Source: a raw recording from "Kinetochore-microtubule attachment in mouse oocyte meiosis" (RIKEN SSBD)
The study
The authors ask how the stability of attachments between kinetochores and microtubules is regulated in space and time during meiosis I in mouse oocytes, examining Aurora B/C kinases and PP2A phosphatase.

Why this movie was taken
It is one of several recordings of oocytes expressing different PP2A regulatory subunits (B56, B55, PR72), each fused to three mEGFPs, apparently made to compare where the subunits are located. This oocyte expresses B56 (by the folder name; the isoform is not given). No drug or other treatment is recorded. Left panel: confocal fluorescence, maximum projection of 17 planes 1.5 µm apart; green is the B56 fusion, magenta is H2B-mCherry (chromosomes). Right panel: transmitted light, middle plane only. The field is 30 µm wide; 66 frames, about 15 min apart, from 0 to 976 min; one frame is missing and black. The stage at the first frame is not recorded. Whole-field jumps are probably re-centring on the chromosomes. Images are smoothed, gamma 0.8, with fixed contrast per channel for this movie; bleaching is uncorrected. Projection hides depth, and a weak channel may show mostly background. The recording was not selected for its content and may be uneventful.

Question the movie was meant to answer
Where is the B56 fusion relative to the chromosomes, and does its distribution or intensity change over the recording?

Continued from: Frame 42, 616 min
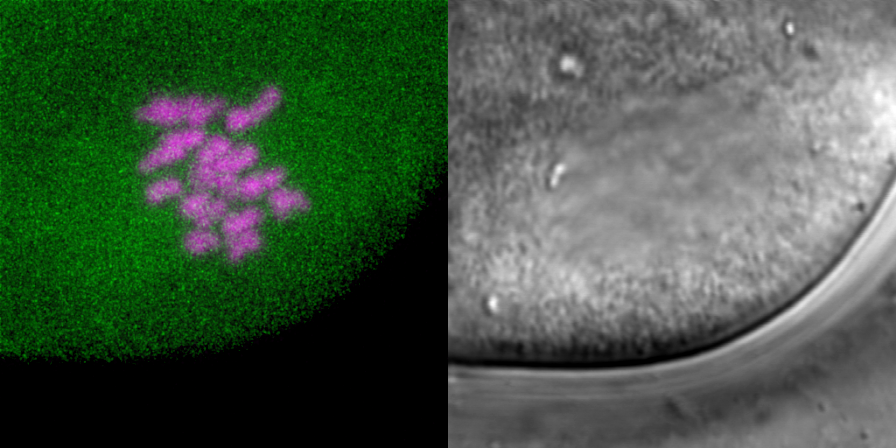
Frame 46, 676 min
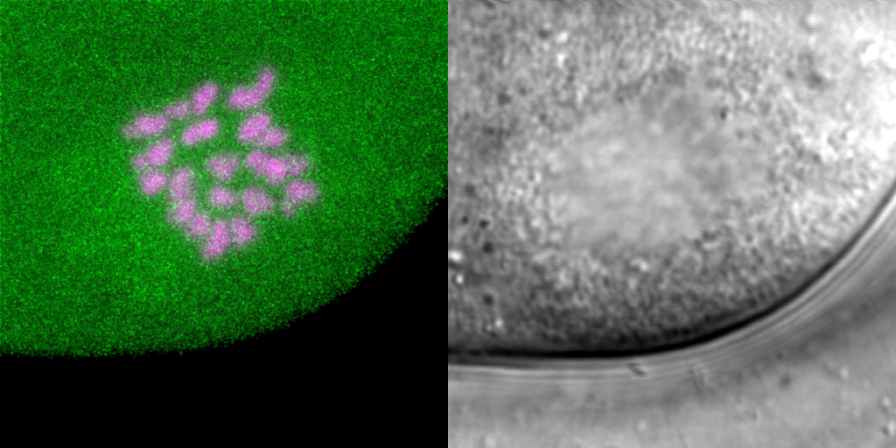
The oocyte is holding its chromosomes in meiosis II without starting anaphase, and their band again tightens and then opens. By 646 min the set narrows to about 10 by 13 µm, with many chromosomes lying obliquely across it as if under tension, but by 676 min it spreads to about 13 by 13 µm. About 20 bodies are now separable, as expected for one haploid set of paired sister chromatids, and several look two-lobed.

The spindle may be tilting toward an end-on view: the granule-poor zone becomes shorter and rounder as the chromosomes spread and lose their shared orientation. The spindle-shaped B56 zone changes in the same direction, from about 19 by 9 µm at 631–646 min to 17 by 10 µm at 676 min, but still shows the oblique axis. If so, the earlier loosening at 571–586 min may also have been partly viewing angle, and an alignment better than "prometaphase II" cannot be excluded. Real loss of alignment would look similar.

The B56 fusion also brightens throughout the cytoplasm from 646 to 676 min, by about two thirds relative to 631 min. Continued translation or a change in imaging depth could explain this; paired centromeric foci remain undetected.

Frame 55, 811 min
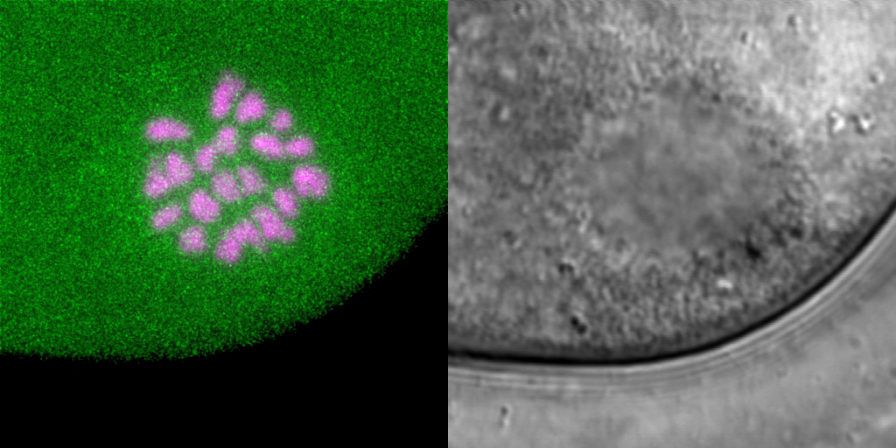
The oocyte is holding its condensed chromosomes in what is probably a meiosis II spindle turned partly end-on, with no anaphase. The set is still open and gapped at 691 min, then becomes a rounded rosette of about 20 spaced bodies by 766 min, about 12–15 µm across through 811 min. It lies within a now nearly round, granule-poor zone whose oblique streaks are no longer evident. The B56 zone also shortens and widens, from about 17 by 10 µm at 691 min to 14 by 11 µm at 811 min. Both changes are expected if the spindle is viewed toward one pole, so the rosette may be a metaphase plate seen face-on; a flattened, unaligned set could look similar. In other oocytes, Emi2 inhibits APC/C and maintains metaphase II arrest until fertilisation (PMC11811201), which would fit this persistence.

The overall B56 signal drops by about 30% at 706 min and stays low to 751 min, then climbs to its highest level so far at 796 min before easing at 811 min. Depth and continued synthesis could both contribute. It shows no centromeric foci; sister foci could overlap in this view, but a strong pool should still show.

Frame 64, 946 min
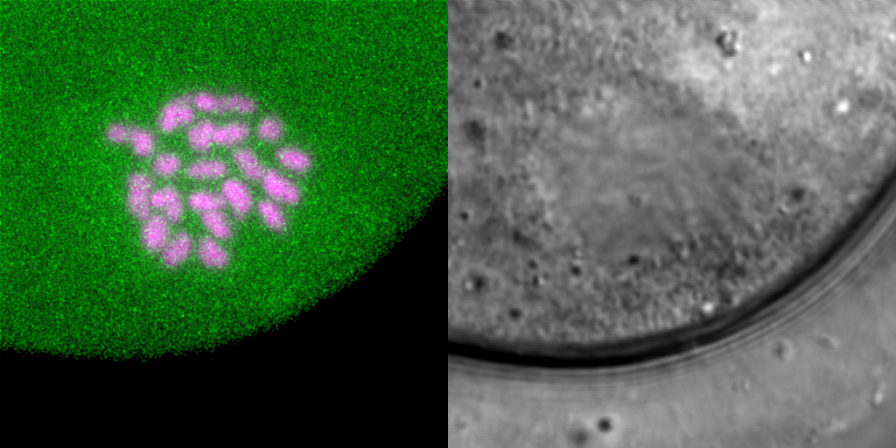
The oocyte continues to hold its meiosis II chromosomes condensed and together, with no anaphase, about nine hours after completing meiosis I. Its roughly 20 bodies stay in an open patch about 12–14 µm across. Many keep recognisable neighbours from 841 to 901 min, so the chromosomes shift only locally, as expected if spindle microtubules hold them. By 931 min one or two protrude from the edge and others crowd together, but the set neither splits nor disperses. This persistence fits Emi2-maintained arrest, though APC/C activity is not measured.

Oblique streaks reappear in the granule-poor zone by 946 min, roughly parallel to several elongated chromosomes. The B56 zone, nearly round at 841–856 min, lengthens slightly again to about 16 by 11 µm. Together they suggest that the spindle is turning back toward a side view, along a direction different from the one at 616 min. The whole spindle has therefore probably rotated, although rolling of the oocyte would look the same. How well the chromosomes are aligned on it remains open.

The overall B56 signal peaks at 886 min, its highest level so far, falls by about a third by 916 min and partly recovers by 946 min. It still forms no paired centromeric foci, so prolonged meiosis II has brought no detectable recruitment to kinetochores.

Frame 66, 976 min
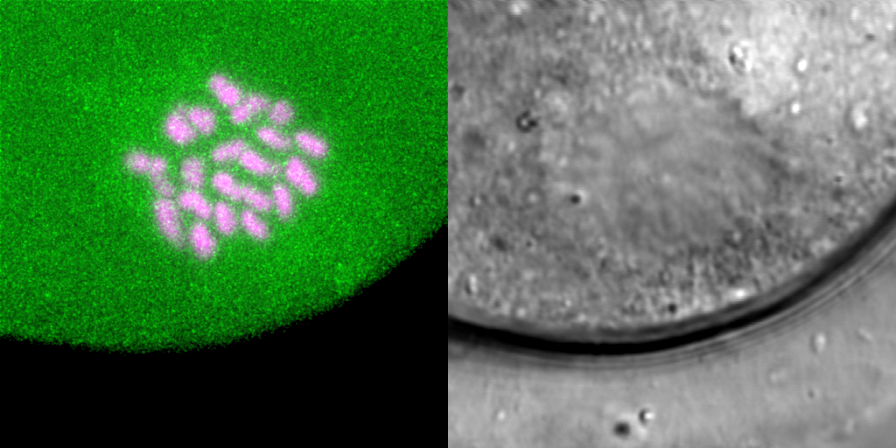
The oocyte ends the recording still holding its meiosis II chromosomes condensed, with no anaphase. The set keeps its size, about 12–13 µm across, but its internal order improves. One body sits apart at the edge at 961 min and the edge has closed up again by 976 min, when many elongated chromosomes share an oblique axis parallel to the streaks in the granule-poor zone. Tension on sister kinetochores along a partly side-on bipolar spindle would explain this. The B56 zone lengthens along a similar axis, to about 17 by 11 µm. This axis is turned by roughly 50–65° from the one at 616 min, so the spindle, or the whole oocyte, has rotated. The chromosomes remain almost as broad along the axis as across it, so a tilted plate and incomplete alignment both remain possible.

The B56 fusion brightens to its highest level around the chromosomes, with a matching rise in the cytoplasm and without paired centromeric foci. Across the recording, its clear redistributions are entry into the nuclear space at envelope breakdown, occupation of a spindle-shaped zone in both divisions, and strong enrichment at the central spindle and midbody. Kinetochore recruitment was never detected, though the cytoplasmic signal could hide a moderate pool.

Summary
This mouse oocyte goes from prophase I arrest into meiosis II. At 0 min its intact nuclear envelope keeps the B56 fusion out of the nucleus; by 15 min the envelope has broken down and B56 reaches the condensing chromosomes. Bivalents separate and spread by 75 min inside a rounded, B56-rich zone. By about 225 min that zone has lengthened and the bivalents stretch along roughly the same direction, as expected if a bipolar spindle is pulling homologous kinetochores apart. They gather to about 15 µm across by 375 min without an obvious plate. Homologues have segregated by 390 min, and a furrow encloses the first polar body by 405 min, leaving a B56-rich midbody in the cleft by 420 min.

The oocyte keeps its own chromosomes condensed with no nucleus seen, consistent with direct entry into meiosis II. They tighten and loosen repeatedly until 976 min without anaphase, on a spindle that appears to tilt and turn. In other oocytes Emi2 maintains such an arrest (PMC11811201); here attachments, tubulin and kinase or phosphatase activity were not measured.

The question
Partly answered. B56 is excluded from the nucleus at 0 min, then stays about 1.1–1.7 times brighter around the chromosomes than in nearby cytoplasm, in a zone that becomes spindle-shaped (225–375 and 571–676 min). A B55 fusion shows a similar perichromosomal excess in the one recording compared, so organelle exclusion may explain it; in worm oocytes it concentrates even inert GFP (PMC11222656). B56 also concentrates between the segregated sets at 405 min and at the midbody from 420 min. No paired foci were detected at kinetochores or centromeres. To be seen here, a focus would have to be roughly twice the local signal in meiosis I, or about 40–70% above it in meiosis II. Around the chromosomes B56 signal swings between frames but rises about twofold from 601 to 976 min, as does the cytoplasm; another B56 oocyte (L20) showed no such sustained rise, so synthesis and imaging depth cannot be separated.

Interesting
1. Absence of kinetochore B56 here is not general. In another B56 oocyte (L23), clear foci mark bivalents from about 165 min, lie at the ends of stretched bivalents before anaphase I, and are strong in meiosis II. That oocyte's cytoplasm is dim relative to its foci, so excess free fusion may mask or outcompete them here. Confidence is high for the difference and moderate for the cause, because each movie has its own contrast. Test with dose-varied oocytes, raw intensities and endogenous B56 staining.

2. The midbody retains B56 for over two hours, from 420 to about 556 min. Other B56 oocytes show a bright body or streaks there, whereas one B55 oocyte with the same tag shows none, although its midbody may lie outside the imaged volume. PP2A-B56 might regulate central-spindle proteins or abscission. Enrichment is nearly certain; function is a guess. Test with a B56 mutant unable to bind LxxIxE motifs.

3. The polar body looks unusually wide, at least 25 µm at 420 min, and its chromosomes scatter over about 30 µm by 511 min. The spindle may have been insufficiently cortical at anaphase, or the body may be flattened. Confidence is moderate for width, low for cause. Measure whole-cell volumes and spindle position. Anaphase timing, about six hours after envelope breakdown, is not unusual here: three other B56 oocytes divide at 376–406 min and a B55 oocyte about seven hours after breakdown.

